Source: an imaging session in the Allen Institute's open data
# The middle layers of visual cortex lose and regain the picture as a mouse winds down

This mouse ran for half an hour and then stopped. Its pupil shrank, its eyelids drooped, and for the remaining 27 minutes it barely moved. Because the screen showed the same film and the same stripes in both halves, the same 690 neurons can be compared in an animal at full stretch and in one that was probably drowsy.

The cells turned down, but not evenly. Their response to the film halved on average and became intermittent, nearly complete for a while, almost absent for ten seconds, then back again, in step with the pupil. Their response to fine stripes fell by two thirds while their response to coarse stripes held. Full-screen stripes took about a fifth of a second longer to get through, and a small patch of them took no longer. This piece of cortex was also unusual in preferring bright spots to dark ones.

## The circuit and the experiment

Primary visual cortex receives the retina's signals by way of the thalamus. Layer 4 takes much of that input, and layer 5 sends output to other cortical areas and to the brainstem. The cells here lay 338 to 418 µm below the surface, in a four-month-old female whose excitatory neurons made the calcium indicator GCaMP6s. The detected cell bodies became sparser and somewhat larger with depth, so the volume probably spans lower layer 4 and upper layer 5. No anatomy confirms that.

Six planes, 16 µm apart, were each imaged six times a second in the Allen Institute's V1 Deep Dive project. Many neurons showed up in several planes, and the 1,418 outlines amount to about 690 distinct cells, each counted once here. Activity is given as a percentage change in fluorescence. The neuropil, the mesh of axons and dendrites between cell bodies, gives a separate, pooled measure of local activity.

The head-fixed mouse was free to run and had no task. It saw drifting stripes (gratings), either full-screen or in a small patch, along with scattered bright and dark spots, photographs, a two-minute film and five minutes of plain grey. The basic responses were ordinary. Of the 690 cells, 43% were tuned to gratings, 31% had a receptive field that spots could map, 32% distinguished photographs and 75% followed the film. About half of the grating-tuned cells responded at least three times as strongly to one direction of motion as to its opposite.

Until minute 32 the mouse ran 78% of the time, typically at 31 cm/s. After that it ran for about 15 seconds in all. Its pupil fell to a third of its running area and the eye opening to two thirds. Head-fixed mice often fall asleep during imaging (Turner and colleagues, 2020), but no brain waves were recorded here, so drowsiness is an inference.

## The film comes and goes with the pupil

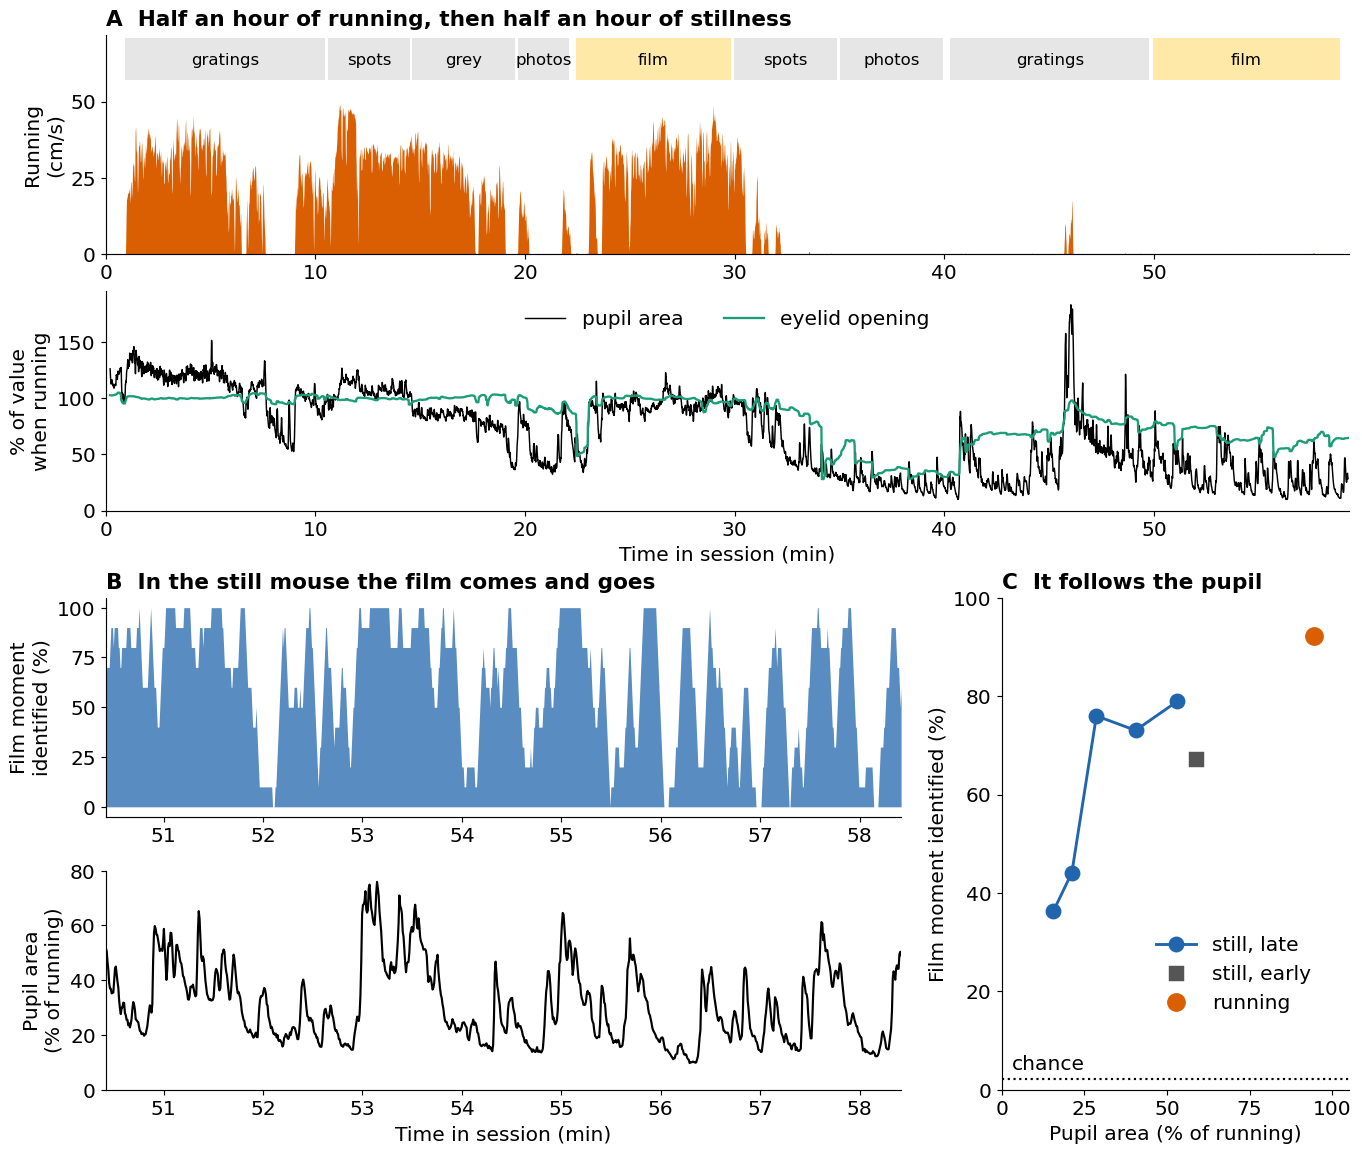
While the mouse ran, half a second of population activity was enough to identify the moment in the film, to within a second, 92% of the time, judged against the other showings. Chance is 2%. In the late, still showings the figure was 62%. Over an equal amount of film, 414 cells responded reliably during running and 155 during late stillness.

That average hides large swings (panel B). The pupil dilated markedly at irregular intervals, typically every 24 seconds, and then shrank again. In the fifth of the time when it was largest, the cells identified the moment 79% of the time. In the fifth when it was smallest, they managed 36%. Most of the loss came once the pupil was below about a quarter of its running area (panel C). Five times in eight minutes, accuracy stayed under one in four for 8 to 14 seconds. Comparing the same scenes across showings, the fidelity of the population pattern correlated with pupil size at 0.60, with a lag of no more than about a second.

The eyelids do not explain these swings, since the eye was about equally open at the smallest and largest pupil sizes. Gaze probably explains a part. The eye drifted by roughly 8° as the pupil shrank, and allowing for its position lowers the correlation to about 0.4. Yet within one narrow band of eye positions, accuracy was 90% during running, 69% during stillness with a larger pupil and 38% with a smaller one.

Nor was the preparation simply fading. The cells' resting brightness held steady, and when gaze was near its running position, which usually meant a larger pupil, they still scored 87% in the late showings. Accuracy had also dipped, to 67%, in the still moments of the very first showing, though the eye was half shut for many of them.

In other mice, rapid dilations track activity in noradrenaline axons in cortex, and the sustained dilation of running tracks acetylcholine axons (Reimer and colleagues, 2016). A plausible reading is that each small arousal briefly restores the flow of signals from thalamus to cortex. One rival remains open: a pupil at a sixth of its running area also admits a sixth of the light. At equal pupil size, fidelity was only slightly better during dilation than during constriction, too little to rule optics out.

## Cell bodies turn down while the neuropil surges

The lapses were not silences, but the cell bodies did quieten. During the film, the average cell produced 1.1 large calcium transients a minute when the mouse ran and 0.5 at the smallest pupil sizes, against 0.2 when the mouse ran in front of plain grey. The part of the cells' activity that repeated with the film was half as large in the late showings, while the part that did not repeat grew no larger. That shrinkage is enough to explain why single cells became less repeatable, with the correlation between showings falling from 0.29 to 0.11. It fell in 82% of cells, and by a similar proportion in the upper and lower parts of the volume.

What remained was mostly the same code. Running and still responses correlated at 0.12, about two thirds of what a weaker but otherwise unchanged response would give. Of the 65 cells tuned to full-screen gratings in both halves, 94% kept their preferred orientation to within 30°, where chance would give half. The wiring that sets a cell's preference seems to stay in force while the drive through it weakens.

The neuropil behaved differently. From second to second it fluctuated more in the still animal, with a standard deviation of 2.2% against 1.5%. But its fluctuations had largely come loose from the film. Their correlation from one showing to the next dropped from about 0.5 to under 0.2.

The contrast was starkest with no stimulus. On grey, the neuropil varied by only 1.1% during running and by 1.8% during pauses. In the 17 seconds recorded after the last film ended, it surged and collapsed every few seconds and varied by 4.0%. This resembles the alternation between active and silent phases that cortex generates by itself at low arousal. The surges were much clearer in the neuropil than in pairs of cell bodies, whose average correlation during the film stayed below 0.01 once the neuropil's share was removed.

## Forty repeats do not wear the response down

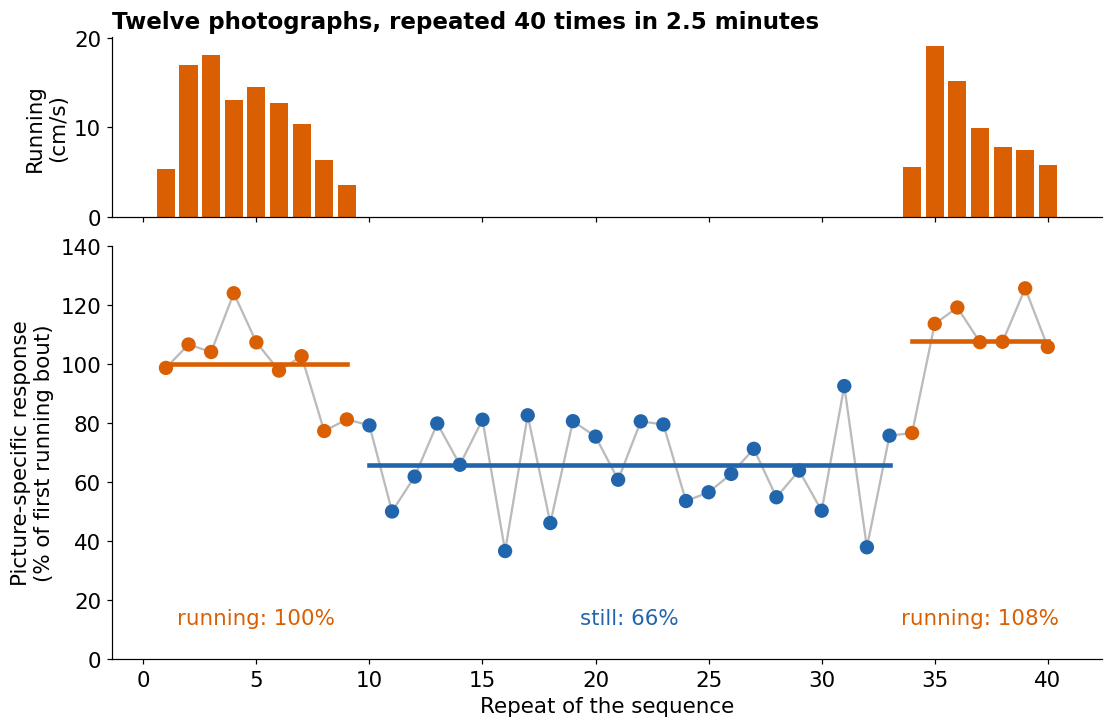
A decline over an hour could be habituation. One short block separates repetition from state. Twelve photographs cycled 40 times in two and a half minutes, and the mouse happened to run for the first nine cycles, rest for 24 and run again for the last seven.

The part of the population response that distinguished one picture from another fell to 66% of its starting size during the rest. It returned to 108% when running resumed. The cells identified the picture on 84%, 68% and 93% of presentations in the three periods, against a chance level of 8%. There was no downward trend within the rest. The pupil shrank by nearly half, but the eye stayed about 90% open, and the response was just as low in the six resting cycles when gaze was near its running position.

When the photographs first replaced five minutes of grey, the neuropil jumped to about 11% above its usual level and sank to 4% by the fourth cycle, some 12 seconds later. The picture-specific response did not decline over those cycles. The mouse broke into a run just as the pictures appeared, and other running starts brought surges of up to 7%, so this may be a nonspecific alerting response, or partly a change in blood flow. On the scale of minutes, state mattered far more to these cells than repetition did.

## Fine stripes lose most

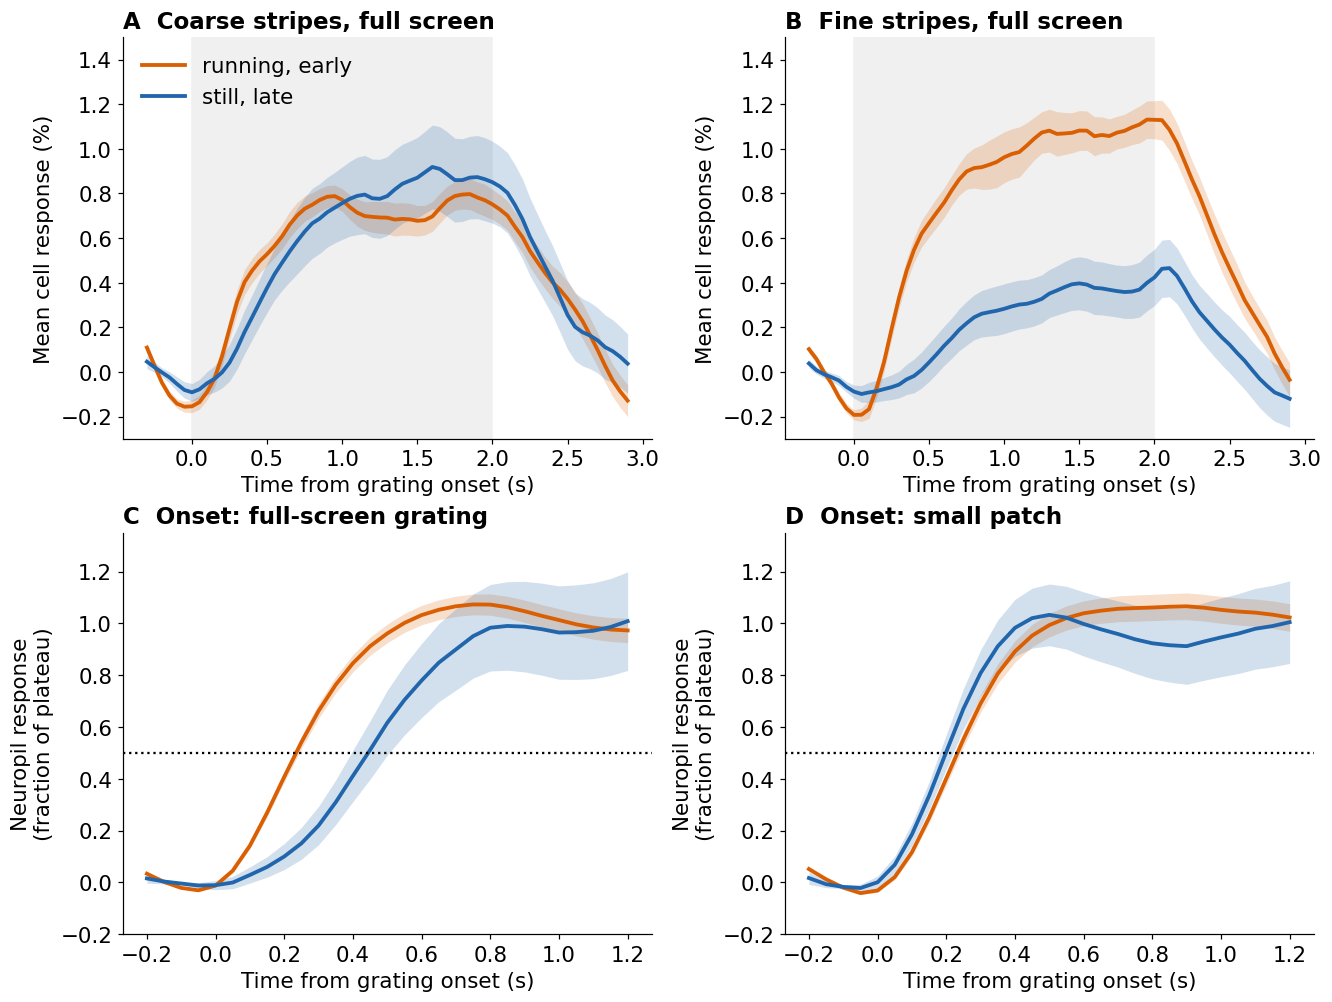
The gratings came in two widths, repeating every 25° (coarse) or every 12.5° (fine). During running, full-screen fine stripes drove the population harder than coarse ones, 0.99% against 0.71% averaged over all cells and directions. In the still mouse 44 minutes later, with the pupil at about half its running area, the order was reversed. The coarse response was unchanged at 0.75%, while the fine response had fallen to 0.31% (panels A and B). Shuffled trials produced so large a reversal less than once in a thousand times, and the neuropil showed the same pattern.

At their best stimulus, the 95 cells that preferred fine stripes kept 40% of their response, and the 134 that preferred coarse stripes kept 74%. Fine-preferring cells made up 49% of the tuned population early and 27% late. A shift in gaze should matter little for stripes that fill the screen.

Running is known to favour cortical cells tuned to fine detail (Mineault and colleagues, 2016). It also preferentially boosts a class of thalamic cells that respond to fine patterns (Aydın and colleagues, 2018). Cells this close to the thalamic input could inherit the effect.

Two observations urge caution. With the small patch the trend was the same but not statistically reliable. And the brief late bout of running, which contained only three trials of fine stripes, restored the neuropil's response but not that of the cell bodies. Elapsed time, or a change in the eye's optics, could therefore contribute.

## Full-screen stripes get through late, a small patch on time

During running, the neuropil reached half its full response 0.23 seconds after a grating appeared, whether the grating filled the screen or only the patch. In the still mouse the patch response was just as quick, at 0.20 seconds. The full-screen response took 0.44 seconds, with a 95% interval of 0.37 to 0.52 (panels C and D). These times include the indicator's own lag, so the differences matter more than the absolute values.

Cell bodies showed the same full-screen delay, from 0.33 to 0.57 seconds, and no slowing for the patch. The delay was present even for coarse stripes, whose final response size had not changed. Only the start was late: the response ended on time, and responses to the ongoing film, another large pattern, showed no such lag. A dimmer retinal image or a generally sluggish cortex should have slowed the patch response too, especially as the pupil was smaller during the late patch trials than during the late full-screen ones.

One possible cause is surround suppression, in which stimulation around a cell's receptive field inhibits its response to the centre. Running is known to weaken it (Ayaz and colleagues, 2013). The guess suggested here is that, in the quiet animal, the sudden appearance of a large grating recruits inhibition quickly enough to cancel the first part of the response. Inhibitory cells were not recorded, however, and the seven late running trials, though too few to be decisive, were as slow as the still ones. The delay may belong to the late condition of the animal and not to stillness as such.

The surround did act on some of these cells. Among 40 tuned cells with receptive fields near the presumed centre of the patch, 45% responded at least twice as strongly to the patch as to the full screen, and fewer did the reverse. Across all 297 tuned cells the balance tipped the other way, 25% against 46%, probably in part because the patch missed some of their fields.

## Bright spots outnumber dark ones

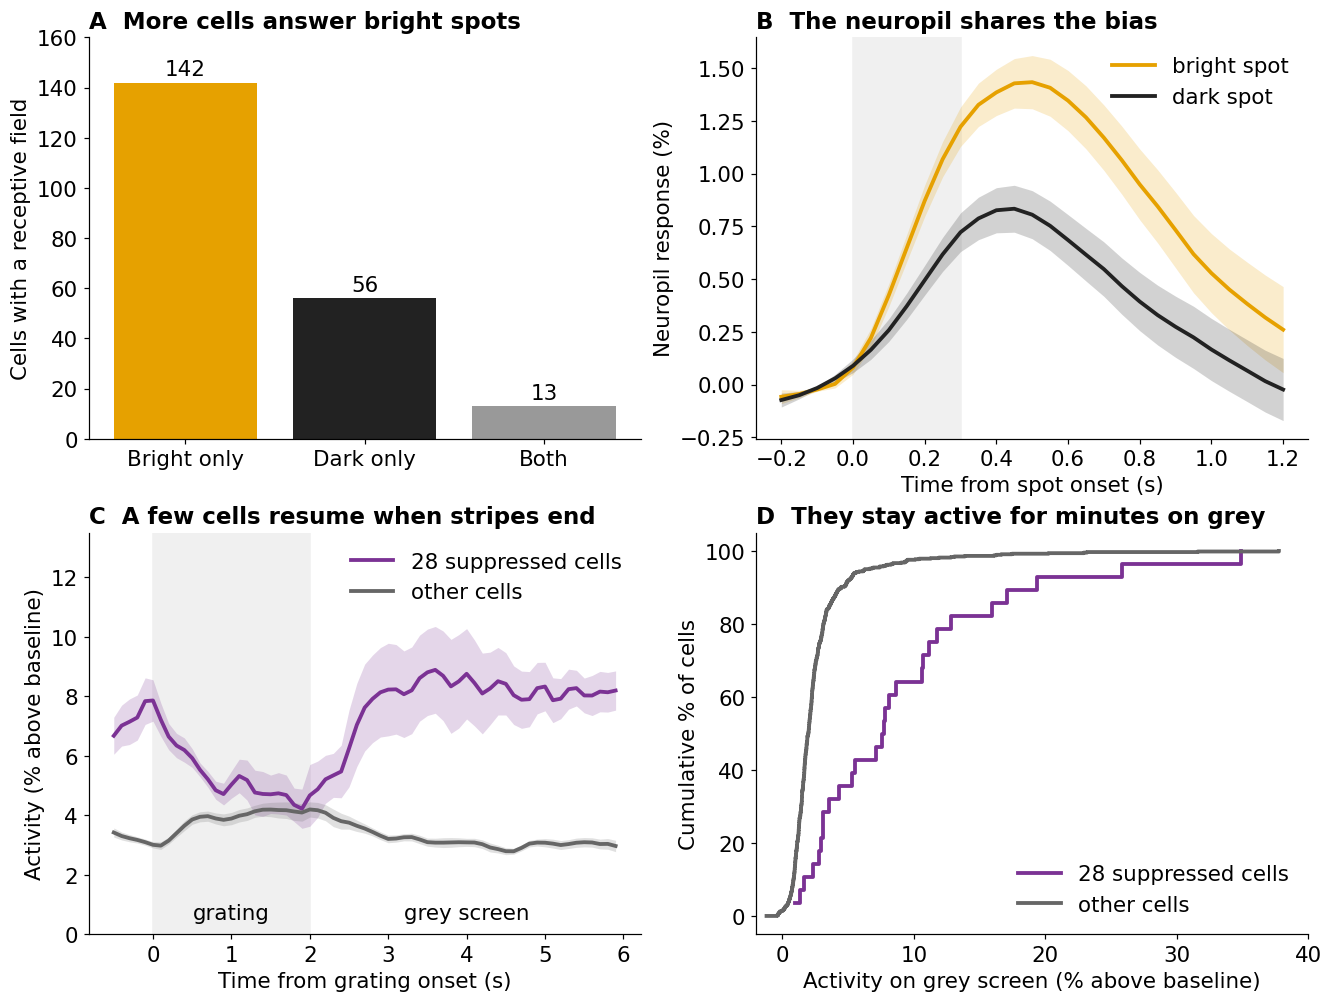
Of 211 cells with a mapped receptive field, 142 responded detectably only to bright spots, 56 only to dark spots and 13 to both (panel A). Bright and dark spots were shown equally often. The bias was about two to one in the first block of spots, during running, and six to one in the second, as the mouse came to rest. It was clear in the upper four planes. The two deepest planes had only 16 single-sign cells, evenly split. The neuropil agreed: during running, a bright spot in the region these cells viewed raised it by 1.3% and a dark spot by 0.8% (panel B).

This is nearly the mirror image of a larger survey of mouse visual cortex, mostly in layers 2 and 3, which found 55% dark-responsive and 27% bright-responsive cells (Tring and colleagues, 2022). That study also found local domains in which one sign dominates, and evidence that they reflect uneven input. This volume may sit under a supply of thalamic axons rich in bright-responsive cells. If so, the bias is broad, because the two kinds of cell showed no significant clustering within the field. Depth could also matter, as could the screen, since no measurement of the spots' actual brightness is available. One site cannot decide between these.

Sparse as they were, covering about 5% of the display, the spots raised mean activity as much as the film did during running. Twenty cells were consistently more than twice as active during the spots as during gratings, film or grey, and all twenty had mapped fields.

## A few cells pick up when the stripes are gone

Most responsive cells fell back when a grating ended. Twenty-eight, 4% of the population, did the opposite: they dropped while the stripes were on and rose when they vanished. When a blank trial lengthened the gap, their average activity climbed from 4.5% to 7.8% within a second and was still at 8.1% three seconds later (panel C).

The long grey period played no part in picking these cells. Their median activity there was 7.6%, against 2.0% for the other cells, and 18 of the 28 ranked in the most active tenth (panel D). The group was as active after four minutes of grey as at the start, and all 28 also followed the film reliably. The count depends on how much neuropil signal is removed, but about a dozen remain with none removed.

The average hides two kinds of behaviour. About a dozen cells rose after full-screen gratings and stayed up, holding about 12% on grey. These are visual cells with a high resting level that patterns can push down. The rest rose only after the small patch, with a rebound that faded over about two seconds, and most were less active on grey. Full-screen stripes did not spare them: in the running mouse, those stripes kept them low even through the one-second gaps.

Cells suppressed by contrast have long been reported at 1 to 5% in the visual system, and in cortex many are inhibitory interneurons of the VIP class (Millman and colleagues, 2020). The cells here are presumably excitatory. They could inherit the behaviour from the thalamus, or they could be steadily firing neurons that receive local inhibition without matching excitation.

## Few cells ignore everything

Only 80 cells, 12%, showed no reliable selectivity for any stimulus, or 20% by a stricter standard. Few were generalists either. Just 36 cells responded to gratings, spots, photographs and film alike, while 136 were revealed only by the film, which was also the longest test.

The unresponsive cells were not dead. They produced a median of 13 large calcium transients in the hour, against 32 for the others. They made up 25% of the quarter of cells with the weakest signals and 6% of the quarter with the strongest, so many were probably too faint or too rarely active to reveal a preference. Neurons that never fired would mostly have escaped detection altogether.

State also shapes such a census. The late, still showings of the film revealed fewer than half as many responsive cells as the running ones, and a large set of 118 photographs came when the eye was only about a third open. In this one mouse, whether a neuron in the middle layers looked visual depended heavily on the minute in which it was tested.

